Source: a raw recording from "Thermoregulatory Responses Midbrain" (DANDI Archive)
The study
The authors image midbrain neurons in larval zebrafish while a laser, its power following a random wave, warms the animal and the tail is tracked, to study thermoregulatory responses.

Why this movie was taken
It is one of many planes and fish, collected to sample activity during changing temperature; it was not picked for its content and may be uneventful. Fish 18 (mitfa-/-, 7 days old, presumably head-fixed) expresses nuclear GCaMP6s across neurons (elavl3:H2B); each dot is a nucleus, brighter when calcium rises. A vglut2a-mCherry channel exists but is not shown. One two-photon plane (4 of 30), labelled ventral midbrain, may include cerebellum and hindbrain. Left: fluorescence. Right: rise above each pixel's 30th percentile; speckle is photon noise, and movement or focus drift can show. 0-490.3 s, 168 frames, about 2.9 s each (7 raw frames averaged, so fast events blur); 1.04 µm pixels; rigid drift correction only; orientation may be rotated or mirrored. Early signal may reflect scan onset. Temperature: 22.3 °C at 0 s, about 25 by 20 s, then fluctuating; highs near 105 s (27.7), 315-320 s (27.3) and 465 s (27.9), lows near 210 s (24.8) and 355 s (24.7). Tail movement is sparse, most at 60-70 s (11% of time).

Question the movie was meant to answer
Does neuronal calcium change as temperature fluctuates or the tail moves, and if so where and when?

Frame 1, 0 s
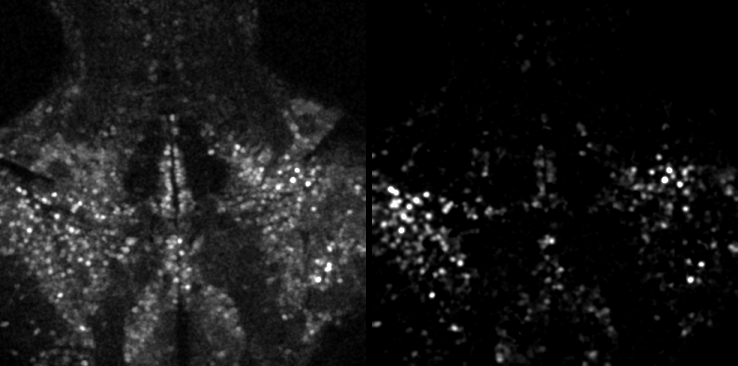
This plane cuts through the larval brain at a level labelled ventral midbrain, possibly reaching cerebellum or hindbrain. Neurons lie in two broad lateral populations and in thin bands lining the midline, probably along a ventricle. The darker areas between them have few labelled nuclei and are probably neuropil or fibre tracts.

When a neuron fires, calcium enters through voltage-gated channels and spreads into the nucleus, where H2B-tethered GCaMP6s brightens. This reporter rises and decays over seconds, so it tracks sustained firing rather than single spikes. In larval zebrafish, heat signals from sensory neurons, including those of the trigeminal ganglion, are known to reach hindbrain circuits that shape swimming. The fluctuating laser tests whether neurons here follow temperature, its rate of change, or tail movement.

At 22.3 °C, the coolest point described, many neurons are already above their own low-activity level. The elevated nuclei are clustered in both lateral populations, more densely on one side, with fewer along the midline and almost none in the narrow part of the brain. Bright nuclei in the fluorescence alone could simply express more reporter. The elevation might reflect a cool-state or spontaneous activity, or a response to scan onset; one frame cannot separate these.

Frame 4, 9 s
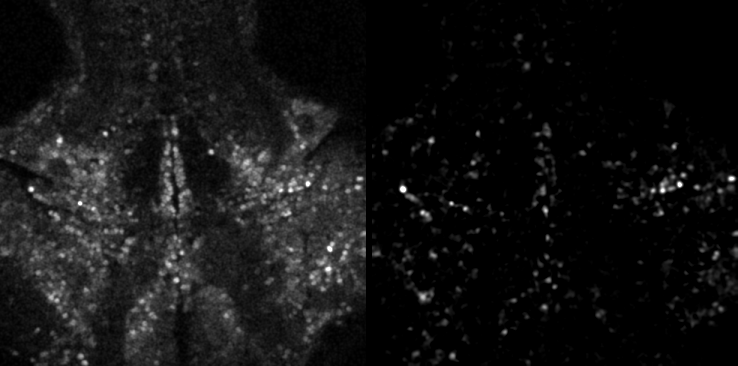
Many neurons in both lateral populations lose their early elevation as the fish warms from 22.3 °C. The loss is greatest on the side that began with more elevated nuclei: its dense cluster dims by 3 s, is mostly gone by 6 s, and changes little by 9 s. On the other side a small group stays elevated, and the midline bands keep a weak signal.

Firing probably dropped near the start and the nuclear reporter then lost its calcium signal, since a fall over several seconds suits slow H2B-GCaMP6s. The start of laser scanning explains this better than warming: in another fish of this study, held at 22.2 °C for its first 10 s, a comparable lateral elevation fell just as quickly. Laser light reaching the eyes might briefly drive visual neurons, though that is a guess. Cool-active neurons falling silent could still add to it here, because warming and scan start coincide.

Part of the loss may be a focus change: the outlines of the lateral tissue shift, and one nucleus beside an elongated structure appears at the edge as its neighbours vanish. A temperature response is therefore unproven.

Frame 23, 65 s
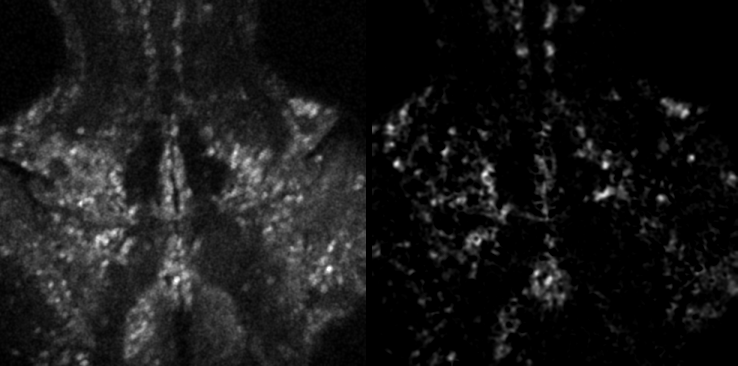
Neurons on both sides fire together briefly near 21 s, small groups then take turns, and the brain physically shifts near 65 s, during the fish's busiest tail movement. At 21 s the paired midline columns of the narrow region, probably hindbrain, reach about three times their resting fluorescence. Medial cells of both lateral populations rise with them, and the columns are nearly back to rest by 29 s. The tail moved about 1% of the time from 10 to 30 s, so firing linked to a small movement is likely, although ten-second averages cannot time it.

Other activity is sparser: a midline nucleus far from the narrow region at 18 s, medial cells near 41 s, one lateral cell at 47 s, and a weak return of the columns at 56 and 62 s. The edge nucleus noted at 9 s is gone by 18 s without an obvious outline shift, so a brief calcium transient explains it better than focus.

By 65 s, nuclei smear and the apparent rise traces nets and boundaries instead of round nuclei, as expected if muscle contraction pushed the brain through the plane. Swim-related firing may be hidden here; the slow reporter should keep it visible once the tissue settles.

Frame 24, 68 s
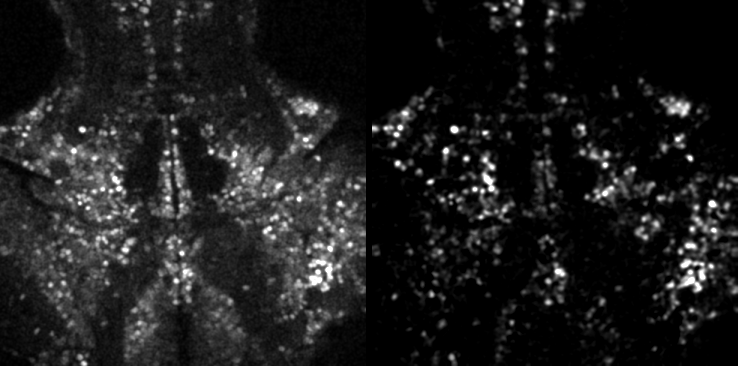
Many neurons on both sides of the brain now carry raised calcium, just after the movement at 65 s and still within the fish's busiest tail-movement period. The nuclei are round and sharp again, so the rise sits in individual cells rather than smeared boundaries. It is strongest in a dense far-lateral cluster on one side, which showed only diffuse signal at 65 s. Scattered medial neurons, both outer lateral corners and the paired midline columns of the narrow region are also elevated, while the cell-poor areas stay dark.

The likeliest cause is firing linked to the swim bout: motor commands, sensory feedback from movement, or arousal could each recruit such a distributed set, and the slow nuclear reporter would still hold that calcium now. Some medial and corner cells were already raised at 65 s, so recruitment probably began during the blurred frame. Warming could have triggered both movement and firing. A small remaining depth shift could also expose different nuclei; gradual decay in fixed positions would favour calcium.

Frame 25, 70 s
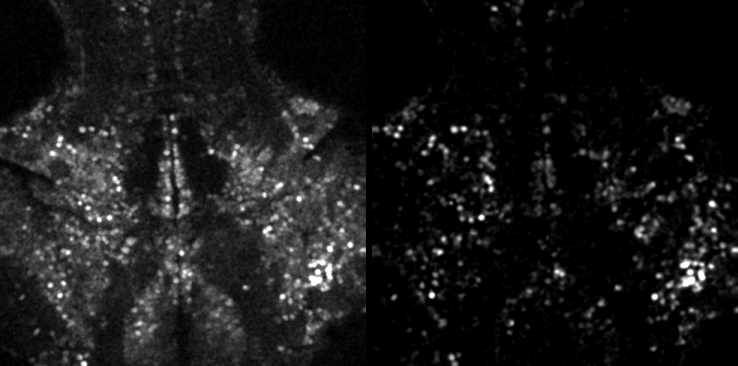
The population elevated at 68 s now splits into cells that hold their calcium and cells whose signal falls sharply within one frame. The dense far-lateral cluster stays bright, nucleus by nucleus, in the same arrangement. This persistence at fixed positions fits sustained firing, or slow calcium clearance after it, around the swim period.

The medial group on that side, the corner cluster and the paired midline columns of the narrow region dim together in under 3 s, the columns to about a quarter of their rise. A nuclear reporter that decays over a few seconds can fall this far once firing stops, so these cells probably fired in a brief burst with the movement while the far-lateral neurons kept going. Swim-linked firing of medial hindbrain and midbrain tegmental neurons is known in other larvae (PMC4841782). The brain is also still returning towards its usual depth after the 65 s displacement, which may deepen the drop.

On the opposite side, scattered single nuclei stand out more, including a neighbouring pair where one was bright before. Some may be newly active, but the settling could also have brought them into the plane.

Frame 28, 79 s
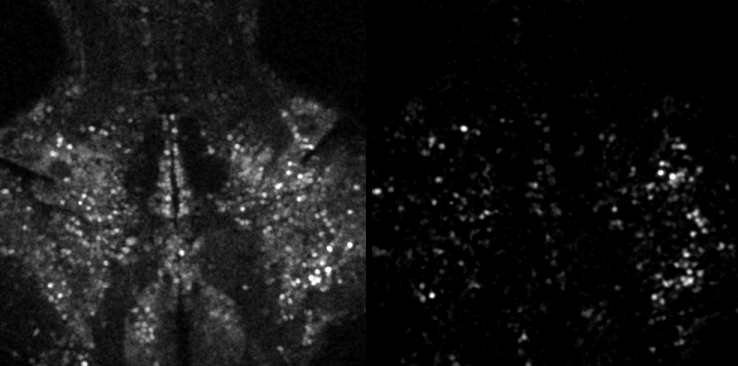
The far-lateral cluster is losing its calcium gradually: nucleus by nucleus it dims at 73, 76 and 79 s, mostly in the same arrangement. This is the slow decay at fixed positions that the 68 s note named as favouring calcium, so these neurons probably fired around the swim bout and are now clearing calcium from their nuclei. A lingering depth drift could add to the fall.

As the cluster fades, other neurons on the same side become prominent. Nearer the narrow region, one nucleus brightens by 76 s and holds, a neighbour joins by 79 s, and a small group between them and the fading cluster strengthens. This could be a later response to the bout, spontaneous firing, or a response to warming; one episode cannot decide.

Most raised cells on the opposite side have dimmed. The paired, rounded midline region regains crisp nuclei from 73 s with little lasting rise, so the brain was probably still settling at 70 s.

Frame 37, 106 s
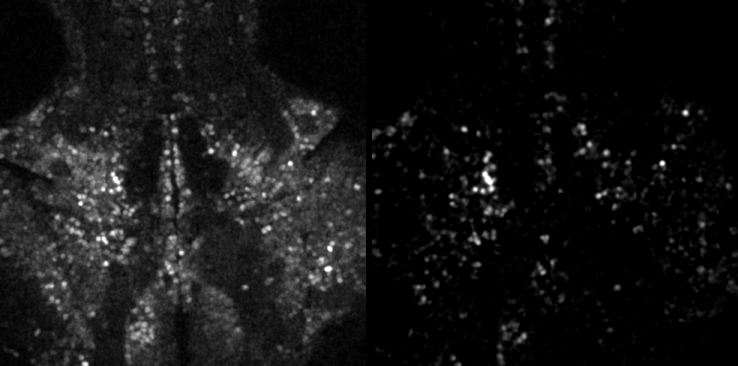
A compact group of medial neurons on the side opposite the fading cluster switches on as the fish nears its 27.7 °C peak. The first nuclei rise by 94 s, are strong by 97 s and stay bright at 106 s, when neighbours join. They start while the tissue outlines hold and no tail movement is tracked (70-100 s), so this is probably sustained firing that a swim did not trigger. Warming could drive it, but so could spontaneous activity.

The far-lateral cluster finishes most of its decay by 94 s, leaving a few nuclei bright in the fluorescence. The small group on its side stays active to 100 s with changing members, then mostly dims by 106 s, so it does not simply follow temperature. A lateral nucleus across the midline rises by 88 s and fades after 97 s.

From 103 s medial neurons rise on both sides together with the narrow region's paired columns, as they did around the 65 s movement. The tail moves again in this period, about 2% of the time, and no displacement of the tissue is evident. Firing linked to tail movement is therefore the likelier cause of this broader rise, near the warm peak but not necessarily because of it.

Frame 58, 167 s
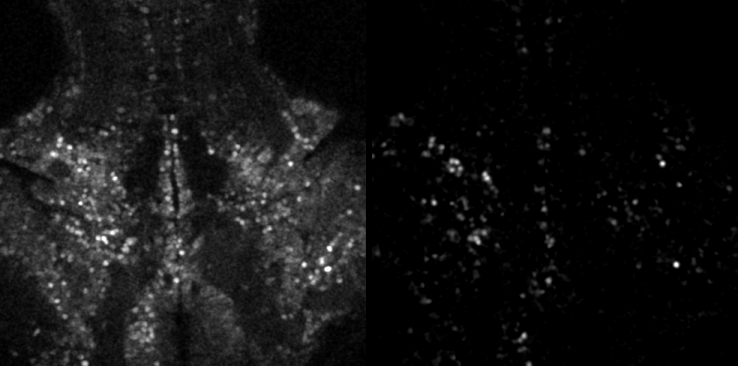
Neurons on both sides fire together again at 153-156 s, when the tail moves about 5% of the time, ending a quiet spell. The narrow region's paired columns jump to nearly four times their resting fluorescence between 150 and 153 s, with medial neurons on both sides and the corner clusters, and lose most of the rise by 159 s. The columns stay faintly visible in place between such events and the tissue outlines hold, so this is probably movement-linked firing rather than cells entering the plane.

Before it, the medial group weakens by 117 s and is nearly gone by 126 s as the fish cools and its tail is still. Just lateral to it, a tight rosette of four or five nuclei is strong from 112 to 126 s, dims to nothing by 135 s, and returns over 156-164 s, just after the movement. The tissue around it keeps its shape throughout, so these neurons probably changed their firing. Neither population simply follows temperature.

On the opposite side, one lateral nucleus stays raised from 126 to 156 s and is lost by 159 s, probably a lasting calcium rise in a single cell.

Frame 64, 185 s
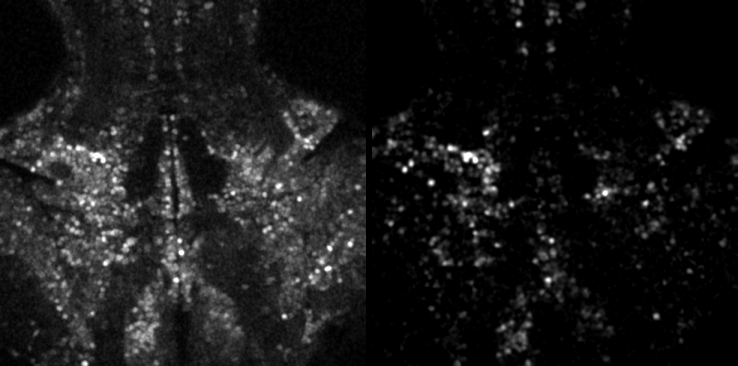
Two bursts of probable movement-linked firing, near 173 and 185 s, bracket sustained activity in a small group just medial to the rosette. That group jumps at 173 s and stays raised to 185 s, even as the narrow region's paired columns brighten at 173 s, fade by 179-182 s and return at 185 s. Its independence from the columns favours lasting calcium in these cells. The rosette behaves differently: it dips at 173 s, recovers at 176-179 s and weakens again at 182-185 s, as if its neurons pause when the columns fire.

At 185 s the rise broadens within one frame: a row of nuclei near the rosette, facing the narrow region, becomes very bright, and medial cells and the corner cluster across the midline rise too. The tail moves about 3% of the time from 170 to 180 s and 5% from 180 to 190 s, so swimming explains both bursts better than a depth shift, though a small displacement could add to them. Only the second recruits the row strongly, so separate movements may engage partly different neurons.

The rise comes before the 210 s low, but cooling is not shown to be its cause.

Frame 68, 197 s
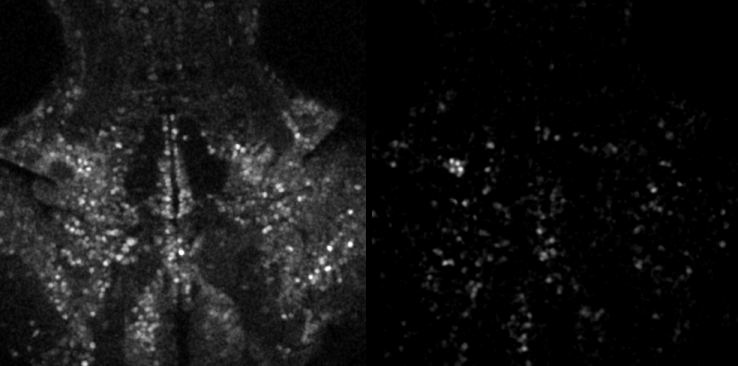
Activity subsides across most of this plane after the burst at 185 s, leaving one compact rosette of about five or six neurons that probably keeps firing as the fish approaches the 210 s low. The bright row facing the narrow region loses about half its signal with each frame, and the paired columns fade by 194 s. That stepwise decay suits calcium clearing from H2B-GCaMP6s nuclei once a brief burst of firing ends, and tail movement falls to about 1% of the time from 190 to 200 s.

The rosette, apparently the one followed since 112 s, recovers by 188 s and is crisp at 197 s. It holds steady while the row and columns fade around it and the tissue beside it keeps its shape, so its calcium is controlled separately from theirs. Its firing could relate to cooling, but it was also strong soon after the warm peak, which argues against a simple temperature code. Recovery after a swim fits both this episode and the one after 156 s.

Midline nuclei far from the narrow region stay raised to 194 s, then weaken.

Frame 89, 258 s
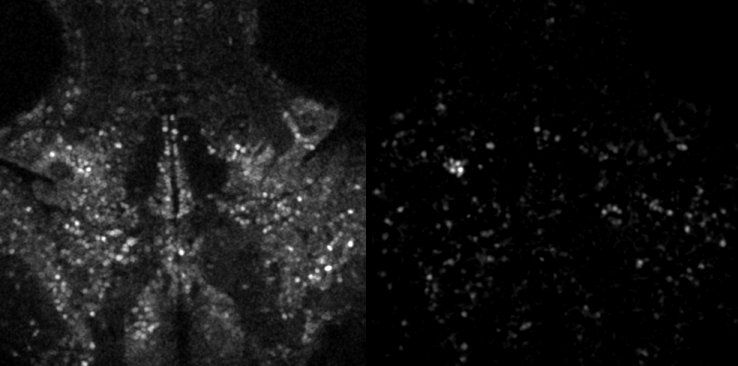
Neuronal firing becomes more widespread as the fish warms after the 210 s low, probably because its tail is moving again. The narrow region's paired columns, medial neurons on both sides and a corner cluster brighten at 223, 235 and 250 s; the tail moves about 4% and 5% of the time over 220-240 s and 2-3% over 240-260 s. Images blur briefly at 232 s, so the brain did move, but sharp frames before and after show the same nuclei raised. Warming may have encouraged the movement, which this movie cannot test.

The rosette fades by 206 s, is silent at 217-220 s, returns weakly by 229-238 s and is strong from 241 s, halving at 250 s as the columns rise and recovering within 3 s. Its active and silent periods do not match warmth or cold, and the tissue around it holds its shape, so they probably reflect firing, with pauses at movements.

Several nuclei on the narrow-region side of the rosette brighten from 229 s, remain distinct at 247 s and fade by 258 s. Two midline nuclei far from the narrow region flare around 229 s, while lateral cells across the midline are bright at 247 s. These staggered timings suggest separate firing episodes.

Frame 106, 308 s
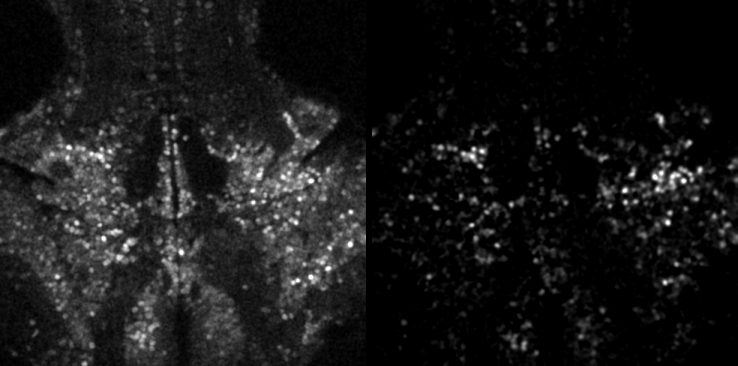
Neurons on the side opposite the rosette probably become more active as the fish nears its second warm peak. Raised nuclei there are few at 291-297 s, spread laterally by 299 s and form a dense cluster by 308 s, some in the same positions. The core builds over about 9 s while the paired columns stay quiet and tail movement is near zero (290-310 s), so a swim does not explain it. Warmth or arousal could. The cluster lies on the side of the one active after the 65 s swim.

At 288-291 s the columns and medial neurons on both sides fire together again, when the tail moves about 4% of the time. The rosette, strong from 276 to 285 s, falls sharply and climbs back by 302 s, with the tissue around it unchanged, so its neurons probably pause with movement. It dims again at 305-308 s as the row beside it brightens abruptly, as at 185 s.

The dip at 267 s is different: the whole image distorts for one frame without tracked tail movement, so the rosette probably left the plane then.

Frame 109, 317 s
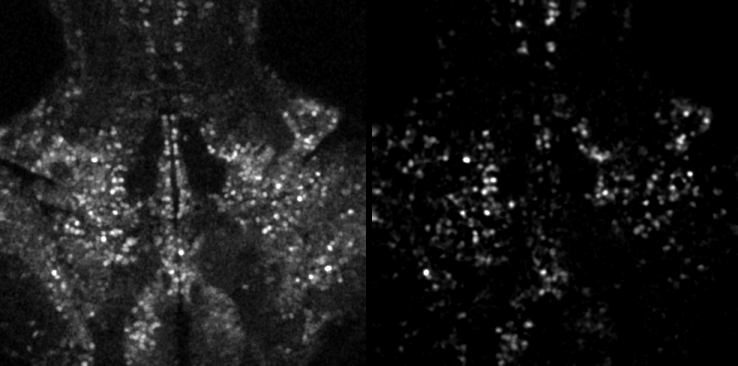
The lateral cluster opposite the rosette loses its raised signal at the second warm peak (about 27.3 °C), so its neurons do not simply stay active while the fish is warm. Its core dims over about 12 s from 308 s, as expected for calcium clearing from nuclei after firing. A compact group of about five nuclei outlasts its surroundings: it remains bright at 311 s, keeps its arrangement with three or four bright nuclei at 314 s, and is down to one by 317 s. The scattered fringe and the row on the rosette's side fade faster, which brief firing could also produce.

At 314-317 s the narrow region's paired columns reach about five times their resting fluorescence, and medial borders on both sides and one outer corner brighten with them. The tail moves about 4% of the time from 310 to 320 s. These cells also fired with movement at 156, 185, 223 and 235 s, during both cooling and warming, so swimming is the likelier driver than heat. The rosette is silent throughout.

One lateral nucleus on the rosette's side, far from the narrow region, brightens by 317 s, probably part of the same episode.

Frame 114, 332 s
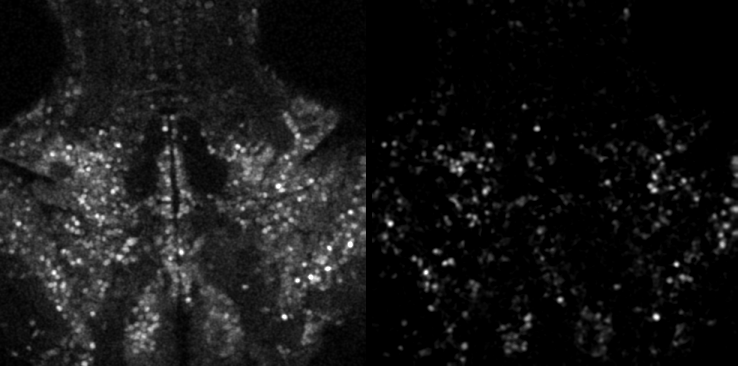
Movement-linked calcium clears from medial neurons as the fish begins cooling from its second warm peak, and scattered lateral neurons take over. The narrow region's paired columns fall to about two fifths of their rise by 320 s and a quarter by 323 s, with the opposite outer corner and the midline also weakening. The chain of medial nuclei on the rosette's side holds to 323 s and then dims over about 9 s. Both time courses suit nuclear calcium, and the slower one suggests that the medial chain fired for longer. Tail movement drops to about 2% of the time from 320 to 330 s and then stops.

The rosette, silent from 311 to 320 s, returns by 323 s, is crisp at 326-329 s and looser by 332 s. The tissue around it keeps its shape, so its neurons probably resumed firing after the movement, as they did after 156, 235 and 291 s. A response to cooling is not established.

Nuclei at the far-lateral edge opposite the rosette appear from 323 s and persist. A lateral nucleus far from the narrow region, seen at 317 s, stays bright in place, making sustained calcium likely.

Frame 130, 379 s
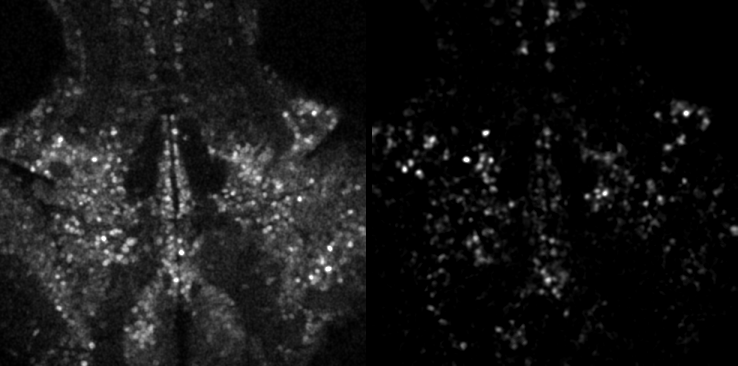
Activity in this plane quiets as the fish cools to its 355 s low, then neurons on both sides fire together at 379 s, when its tail moves again. From 332 to 373 s the tail is almost still, the columns stay silent and the tissue holds steady, making this the cleanest test of temperature so far. The rosette weakens in place from 335 to 346 s, lingers to 352 s and is silent from 361 s, with the tissue around it unchanged. A few nuclei beside the opposite cleft are bright at 341-349 s and decline slowly, probably a separate firing episode.

No population-wide rise marks the low. Signal keeps thinning to 373 s, although the fish has been rewarming since 355 s, so the quiet does not simply follow temperature. Lack of movement may explain much of it. This also weakens the cool-state explanation for the elevation at 0 s, though 24.7 °C is milder than 22.3 °C.

At 379 s the columns, medial borders, midline and an outer corner brighten together. The tail moves about 4% of the time from 370 to 380 s after four still windows, so firing linked to that movement explains the burst best. Recruitment by rewarming is not shown.

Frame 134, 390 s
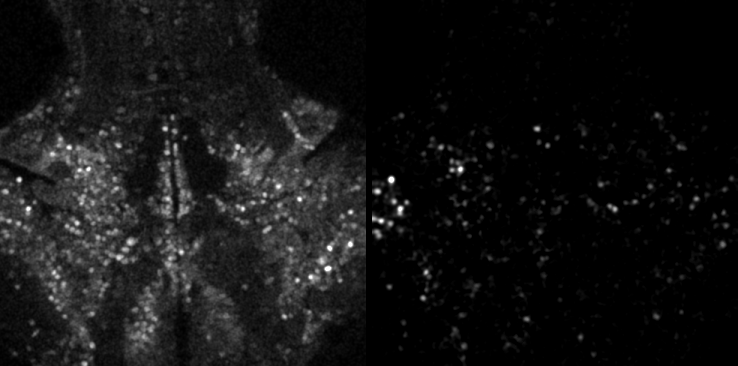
The burst at 379 s clears from movement-linked neurons as the fish rewarms from the 355 s low, and other groups take their turn. The narrow region's columns fall to about a quarter of their rise by 382 s and are nearly at rest by 388 s, along with the midline rise. The very bright nuclei singled out at 379 s dim within one frame while others nearby rise, so brief firing is likely in some of them. No tail movement is tracked from 380 s, which fits one short episode followed by calcium clearance.

The rosette climbs steadily from near silence at 379 s to a crisp group by 390 s. The tissue around it is unchanged, so this is probably a gradual return of firing after the movement rather than re-entry into the plane.

Far-lateral neurons on the rosette's side begin to appear at 388 s and form a bright group of about eight by 390 s. Diffuse tissue beside the cleft turns dotted with nuclei at the same time, so a local plane change could contribute to warmth-driven or spontaneous firing there. One lateral nucleus on that side, far from the narrow region, is bright at 385-388 s, then dims in place, possibly a brief calcium rise.

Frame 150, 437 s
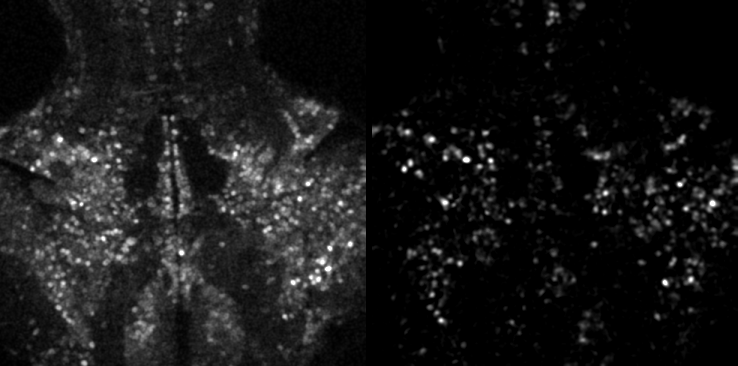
A compact group of about five neurons on the side opposite the rosette probably fires as the fish warms toward its last peak. It emerges by 399 s, is crisp at 405-414 s and narrows to two bright nuclei by 423-429 s, while the narrow region's columns stay silent and no tail movement is tracked (380-430 s). Loss of some members while neighbours hold in place fits separate slow calcium signals. Overall activity stays sparse to 429 s, so warming alone does not recruit the population.

The rosette is crisp at 399-402 s, fades by 405 s and is silent from 408 s. The surrounding tissue does not change, so its neurons probably stopped firing, this time without any tracked movement. The far-lateral group on its side is mostly gone by 399 s.

At 435-437 s signal rises on both sides, most densely opposite the rosette, and the columns and outer corner return. The tail moves about 5% of the time from 430 to 440 s, so this is probably the same movement-linked set firing again, with other lateral neurons added. Warmth could contribute to the lateral part, as at 308 s, if individual nuclei persist.

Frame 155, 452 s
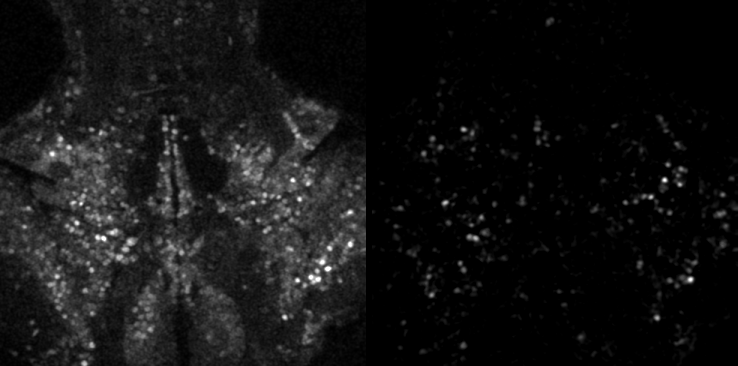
Raised signal falls across most of this plane as the fish warms toward its last peak, so warmth is not recruiting the population as a whole. The narrow region's columns lose most of their rise by 440 s and continue down at 443 s, and the row on the rosette's side roughly halves with each frame. Calcium clearing from nuclei after the 435-437 s burst explains both, since tail movement stops at 440 s. The lateral population opposite the rosette fades more slowly, with some nuclei holding their positions while they dim to 449 s, so those neurons probably fired for longer after the movement.

A few neurons show their own episodes. On that opposite side, one lateral nucleus far from the narrow region stays bright in place throughout, while another nearby rises from 440 s, peaks around 446 s and is faint by 452 s, a time course that suits this slow reporter. On the rosette's side, one lateral nucleus holds to 449 s, then weakens. The rosette itself returns only weakly at 440-443 s.

At 452 s, a compact group of nuclei stands out opposite the rosette, but one frame cannot separate new firing from entry into the plane.

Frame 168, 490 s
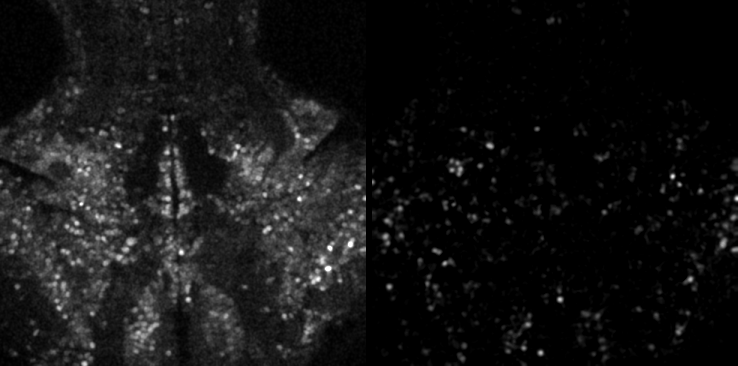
A compact group of neurons opposite the rosette probably fires across the 465 s peak (27.9 °C), the warmest of the movie. Five or so nuclei are intense at 458 s while the rest of the plane quiets. Two or three stay bright at roughly the same site to 484 s, then weaken by 490 s. Persistence through changes in the surrounding tissue supports calcium for the group uncertain at 452 s, though its arrangement varies and individual cells may differ.

At 461 s the paired columns, medial neurons on both sides and the outer corners fire together, and again at 482 s; the tail moves about 2% of the time around both. Movement therefore explains these bursts better than warmth alone. A medial cluster beside the compact group at 470 s is sparse by 479 s. At 484 s the rise turns net-like and spans even the rounded lobes, as true brain displacement would produce; most is gone by 490 s, when far-lateral nuclei and the rosette appear.

Overall, a set of neurons on both sides fired repeatedly with tail movement, other groups fired in separate episodes, and no population here reliably tracked temperature.

